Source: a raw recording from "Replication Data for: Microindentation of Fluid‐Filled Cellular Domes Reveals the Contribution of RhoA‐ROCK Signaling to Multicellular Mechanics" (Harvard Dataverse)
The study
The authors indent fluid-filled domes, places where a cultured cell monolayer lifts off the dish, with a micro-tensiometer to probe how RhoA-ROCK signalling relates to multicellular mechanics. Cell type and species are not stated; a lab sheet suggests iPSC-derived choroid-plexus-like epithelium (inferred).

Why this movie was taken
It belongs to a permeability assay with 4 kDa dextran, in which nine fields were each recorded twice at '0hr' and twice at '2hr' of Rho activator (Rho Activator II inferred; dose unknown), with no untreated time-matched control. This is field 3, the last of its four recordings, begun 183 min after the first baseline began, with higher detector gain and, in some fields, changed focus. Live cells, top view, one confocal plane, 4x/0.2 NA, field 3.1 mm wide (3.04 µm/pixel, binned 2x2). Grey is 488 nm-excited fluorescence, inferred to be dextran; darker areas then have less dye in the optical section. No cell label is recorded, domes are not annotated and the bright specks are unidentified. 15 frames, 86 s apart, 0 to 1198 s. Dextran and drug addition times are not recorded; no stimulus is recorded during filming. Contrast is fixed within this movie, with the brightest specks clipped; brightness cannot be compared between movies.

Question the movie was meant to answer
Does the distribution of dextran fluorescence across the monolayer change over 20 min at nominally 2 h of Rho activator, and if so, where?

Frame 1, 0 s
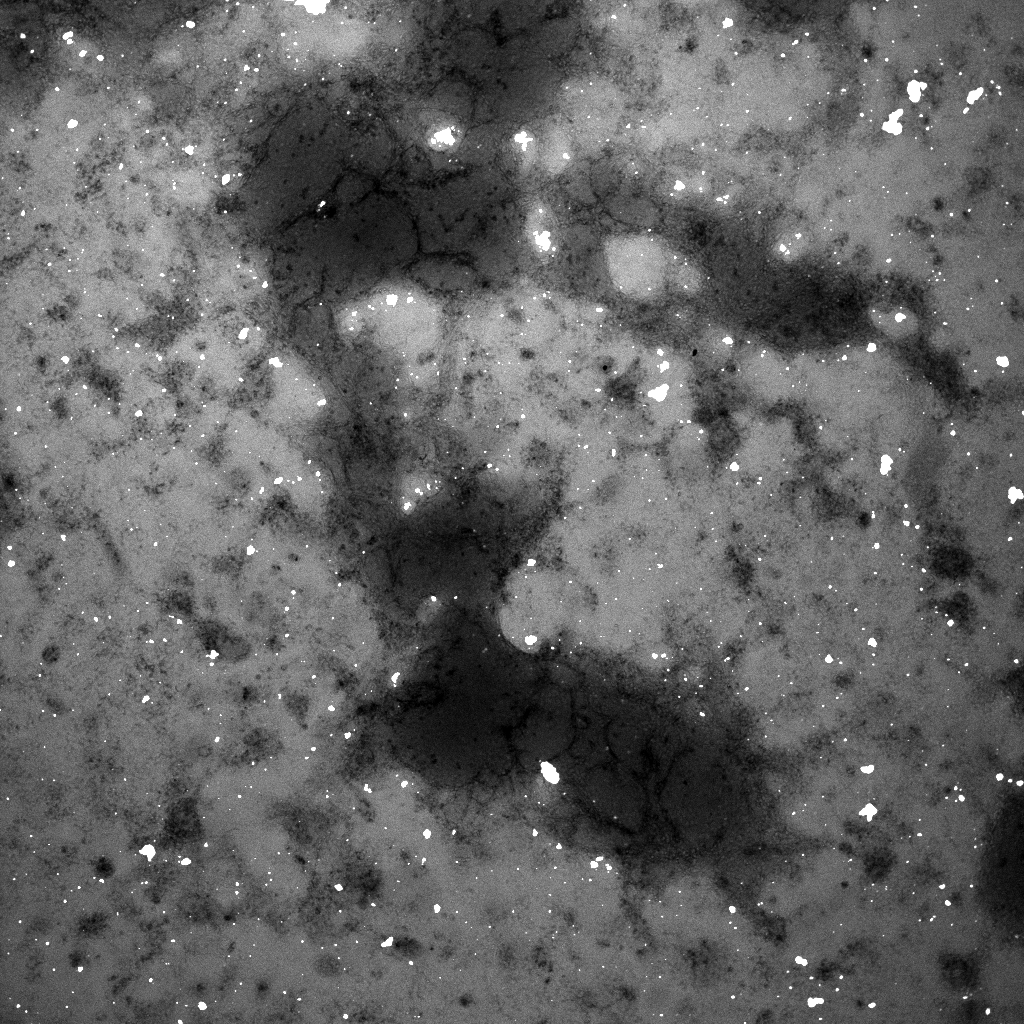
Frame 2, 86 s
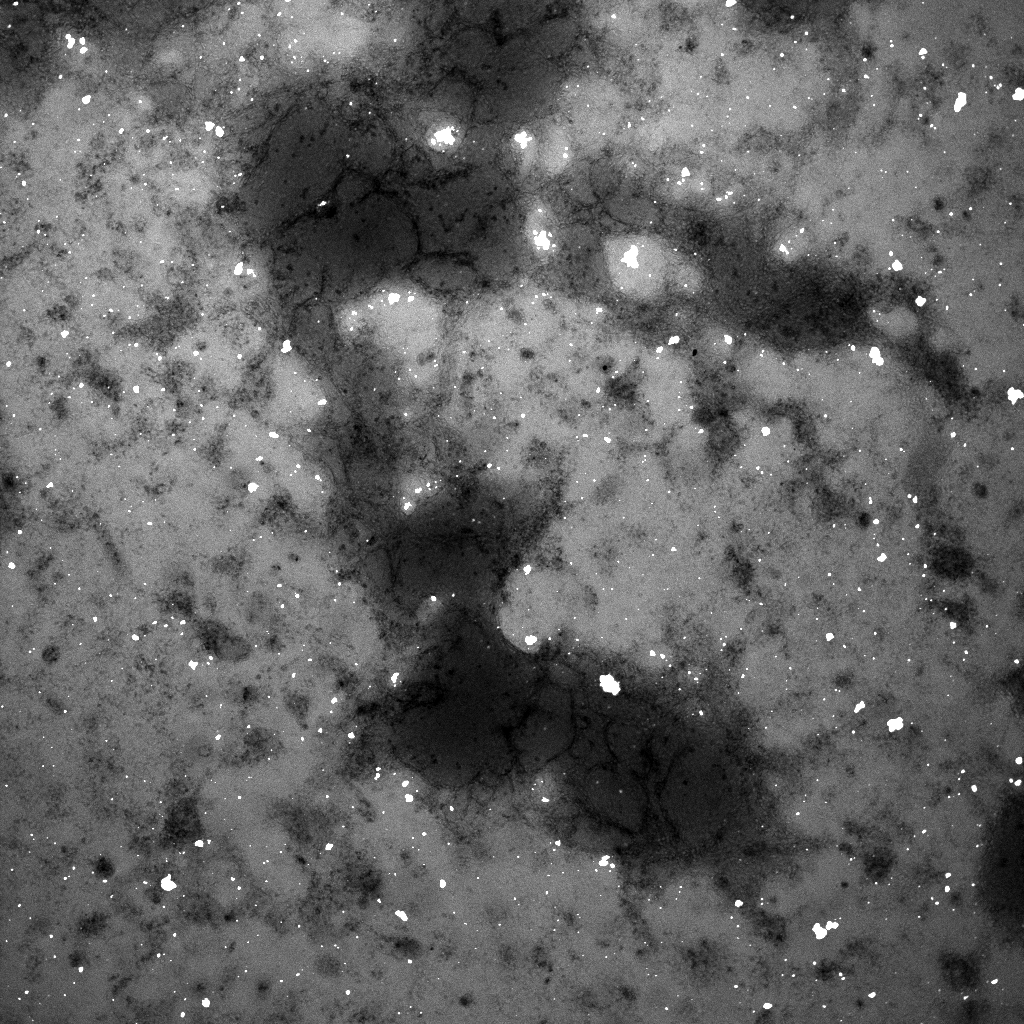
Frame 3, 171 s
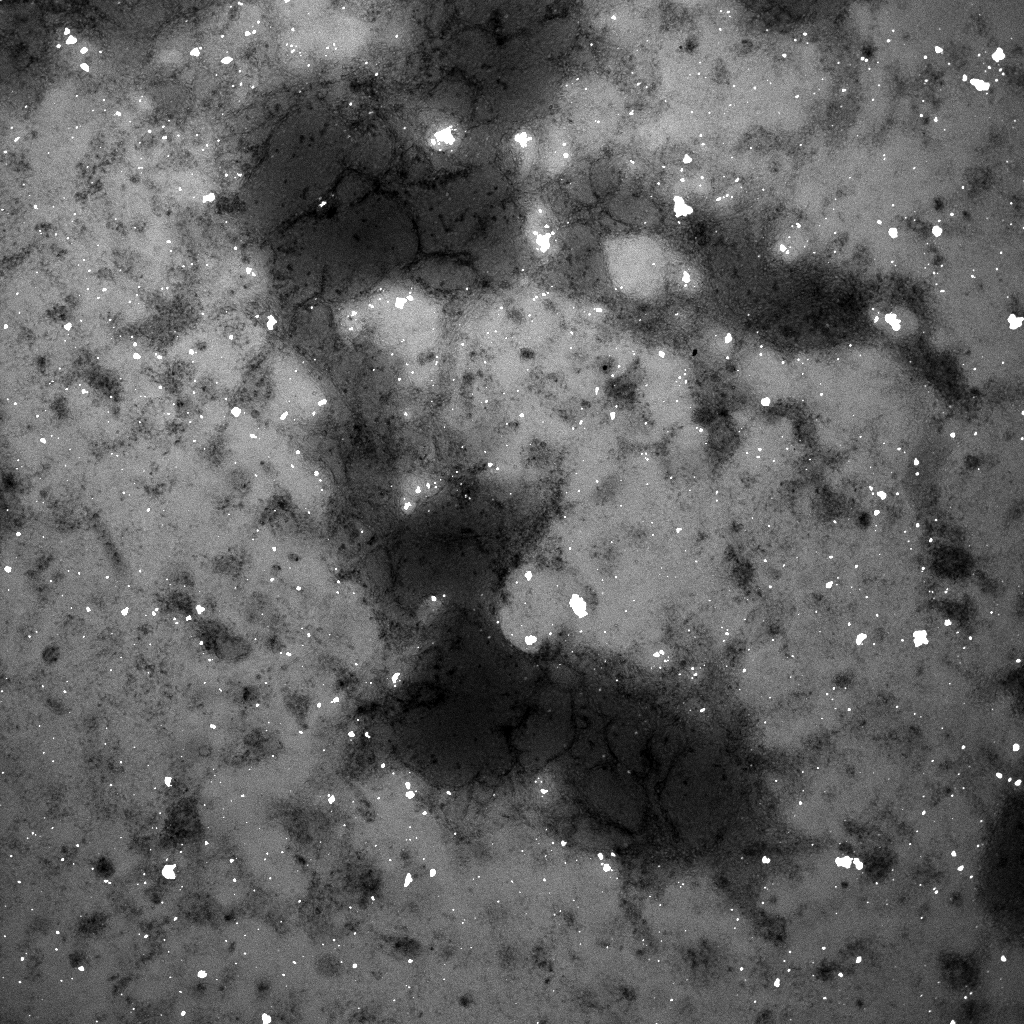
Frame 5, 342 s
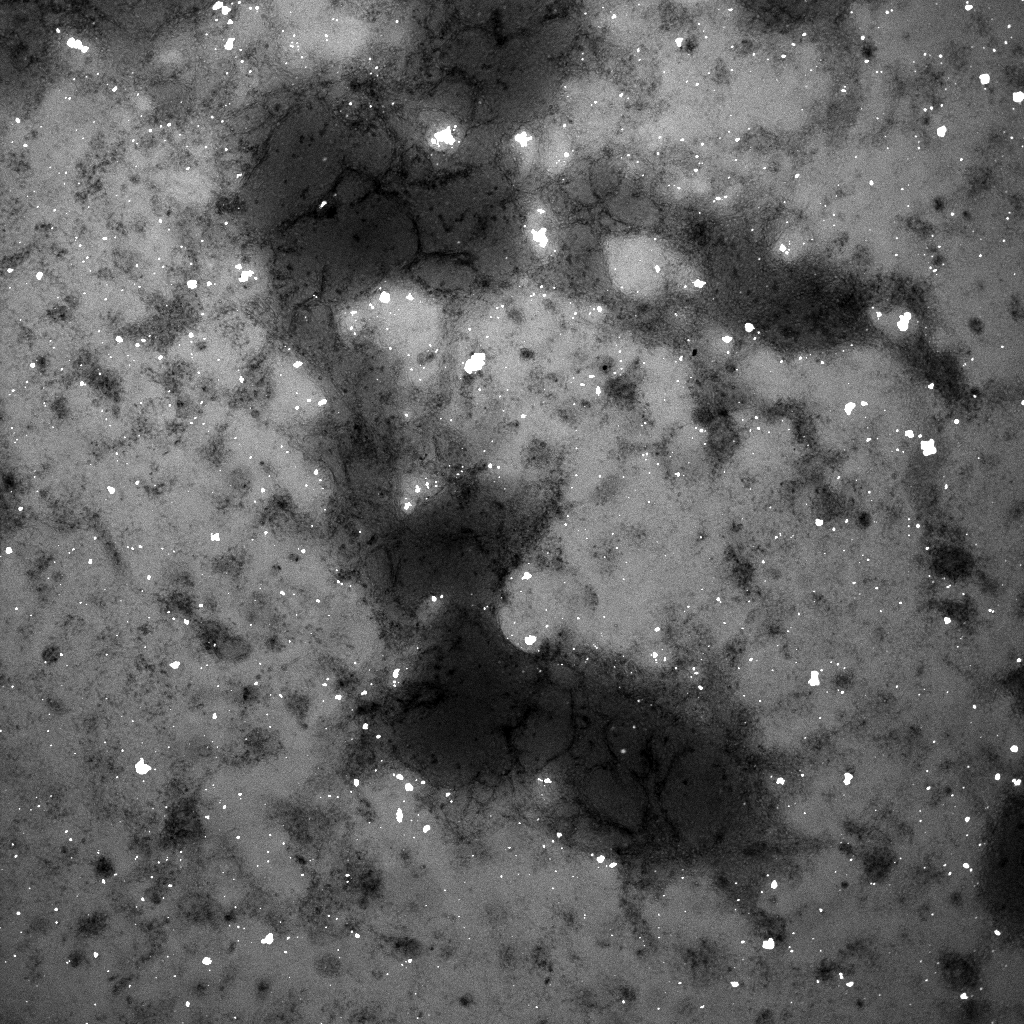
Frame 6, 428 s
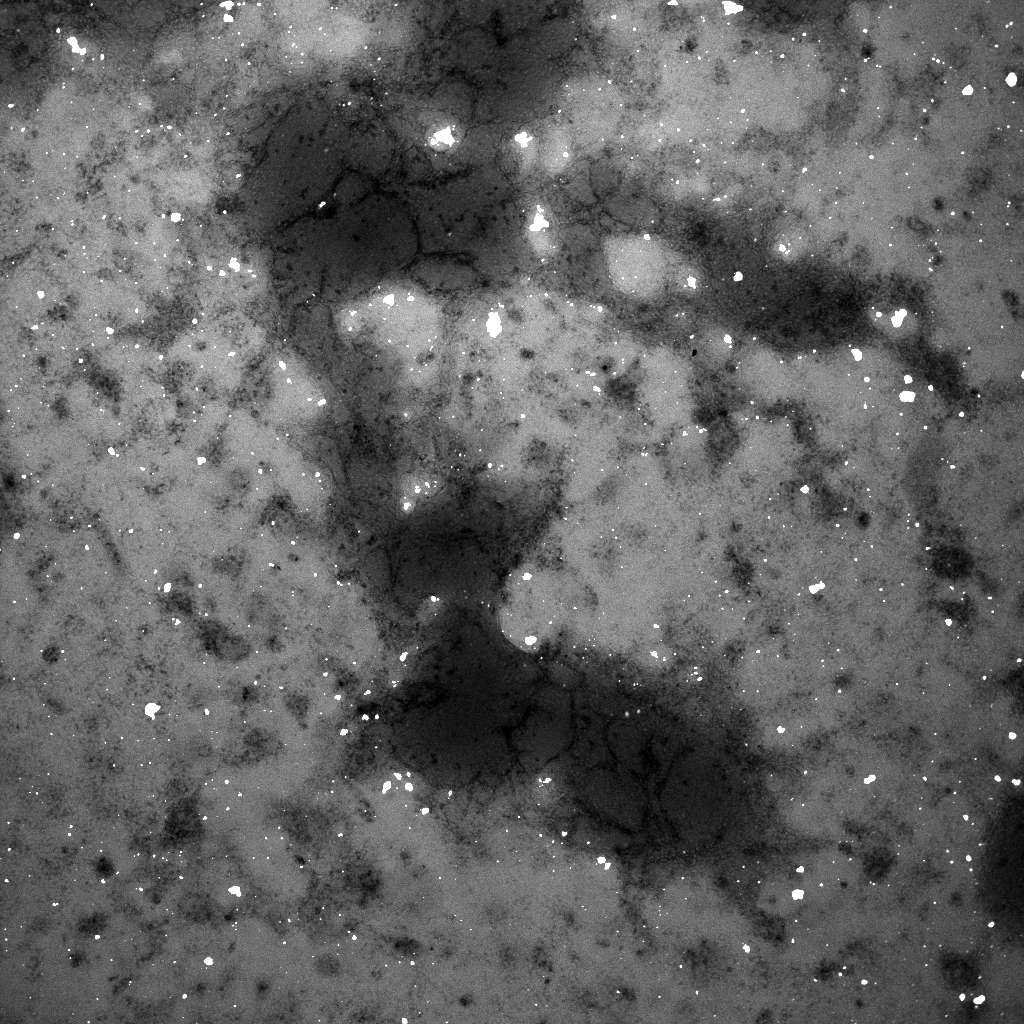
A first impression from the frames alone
One compartment of the sheet gains dextran signal almost steadily while most neighbours stay flat. Measurements in the notes, corrected for shared brightness change, show about +5% at 342 s, +8% at 513 s, +11% at 770 s and +15% at 1198 s. The next strip gains about a third as much, and most other dye-poor compartments change by no more than about 3%. The ridges stay sharp and in place, so a general focus drift is unlikely. The near-linear rise, with one slower stretch before 1027 s, would fit slow dextran entry through a few loosened junctions into sealed fluid still far from equilibrium. The smaller rise next door would fit a seam that passes a little dye, or scattered light from the first compartment. Slow sinking of this patch of tissue could look the same. The notes record a neighbouring field with one compartment up about 10% and another down about 6%. Simple leakage does not explain a fall, so local height or volume changes must stay open. Rho activation cannot be assigned as the cause without an untreated control.

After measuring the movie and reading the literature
One dark dome patch brightens faster than others
In a cell sheet bathed in fluorescent dextran, one dark patch (probably a fluid-filled dome) brightened steadily over 20 minutes while most other dark patches matched a shared background change, but the recordings cannot show whether dye leaked in or the tissue sank.

What cannot be tested comes first: with one focal plane, one small dextran and no untreated time control, these movies cannot show whether dye enters a dome or the dome sinks, or whether Rho activation matters.

Domes are places where an epithelial sheet lifts off the dish over trapped fluid. In this dye-filled medium the large dark patches are presumably domes (inferred). The first reader saw one ridge-bounded dark compartment brighten while most neighbours stayed flat.

That is there. The core rises 36% in 20 min against the bright sheet and in raw counts, 21.3 to 28.1. Registration holds to 0.15 px and specks are not responsible. Sheet-only normalisation makes 73 of 79 dark tiles rise, but isolated dark spots in ordinary sheet rise too. Using those spots as a second anchor removes the shared part: the median dark tile is then flat, and 7 of 79 tiles stand out, all in this compartment. The corrected gain is about 11-24%, bracketing the reader's 15%. The next strip's smaller rise is within the spot noise after correction (0.104 against SD 0.083).

It repeats in 1 of 3 other late movies: a large dome in field 2 (0.213 %/min), where half of the dark tiles rise above the null. Fields 4 and 5 have no outlier tile. Neither of two baselines shows a fast dome, but the same field's baseline has four frames and is too noisy.

Slow dextran entry is my leading explanation (about 45%): lumen-to-ridge difference grows from 12.0 to 14.8 counts and the darkest compartment converges on its neighbours. Against it, the ridge brightens too, and the rate did not persist: the core stood only about 3 points above its baseline after some 170 min, when the present rate would have added tens of points. Changed gain and focus weaken that comparison. Sinking by a few micrometres into a tens-of-micrometres-deep optical section is nearly as likely (about 35%); a relative movement of about 2 micrometres between this compartment and its right-hand neighbours is compatible but near the detection limit.

Rho activation cannot be credited. One field 2 dome went from 0.027 to 0.250 %/min, another area barely changed, and field 2 dome interiors rose already at baseline (0.073 against 0.003 in spots).

The paper itself was not available; the record does not report this. The nearest paper opened, PMC8305272, describes discrete leaks and RhoA effects on leak permeability. What is left as new is unequal brightening of neighbouring domes, cause unknown. A z-stack and a larger second dextran would decide.

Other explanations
Sinking or partial deflation of this compartment, adding dyed medium above it within the optical section (about 35%). For: a 4x/0.2 NA section is tens of micrometres deep, so a few micrometres could supply the rise (inference); ridge and lumen both brighten; patches in A shifted about -0.25 px and in B, C, D +0.5 px in x, a relative movement near 0.75 px, about 2 micrometres, at 0.25 px precision and near the limit. Against: edges nearly stationary, texture slopes 0.92-1.04 in A; but a pinned dome could sink without these changing.
Shared focus drift, haze, gain or offset (about 10% as the whole cause; likely for the shared part). For: isolated spots rise and nearly all tiles do before correction. Against: the compartment survives the two-anchor correction while equally dark regions do not (right edge 18.7 counts, -0.013; C 24.0, 0.028).
Patch-local optical effect of unknown kind, or dye uptake/binding by cells (about 10%): no cell label, cannot be tested.
Rho activation as the cause: not assignable. Field 2 dome 1 went from 0.027 to 0.250 %/min (sheet-only), dome 2 0.072 to 0.142, upper right 0.067 to 0.127, but field 2 right 0.141 to 0.155; no time-matched untreated control.
Bright specks: rejected.

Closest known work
Nearest opened: PMC8305272 (The Epithelial Cell Leak Pathway, review; passages). Same: 4 kDa dextran uses the leak pathway, RhoA activation raises it in MDCK II, and few, discrete leak sites are reported (Stephenson et al. 2019, Xenopus; Richter et al., MDCK). Differs: no per-dome filling; the Xenopus leaks stay open no more than 5 min. PMC10690596 (AFM of domes; opened, passages): domes are pressurised lumens and contract when actin is depolymerised, which supports the sinking rival; no dye result in passages read. PMC2250804 (endothelial domes over neutrophils; not opened) and PMC12963463 (cell-type differences in gut dextran entry; not opened) are related by abstract opening only. Left as new: unequal brightening of neighbouring dome compartments in one sheet, cause unknown; not found in ten searches of the open library.

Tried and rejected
Specks: rejected. Gross lateral drift: rejected; the test recovered an injected 1 px shift, A moved at most 0.5 px, though some upper-territory patches shifted up to 1.25 px. Gross defocus: no texture loss in A; micrometre sinking not testable. Processing: movies are binned, 8-bit, contrast-scaled per movie, single plane. Median filtering and normalisation did not create the rise (raw counts 21.3 to 28.1), but sheet-only normalisation made dark regions look generally rising. Black level and optical-section depth could alter the percentages, and projection of dye above the tissue into the section could produce the effect. Integer-median ratio maps looked speckled at low counts; means used instead. Entry front: not seen in A. Falling compartment in a neighbouring field: with sheet-only normalisation one field 5 tile fell (-0.098+-0.013); two-anchor, no tile fell below null-2 SD in any movie, so not supported, exact box unknown. Start brightness weakly predicts slope (r -0.44, -0.27, -0.05, -0.07 in the 2h fields). Checks failed and were rerun as 17, 24; a check failed.

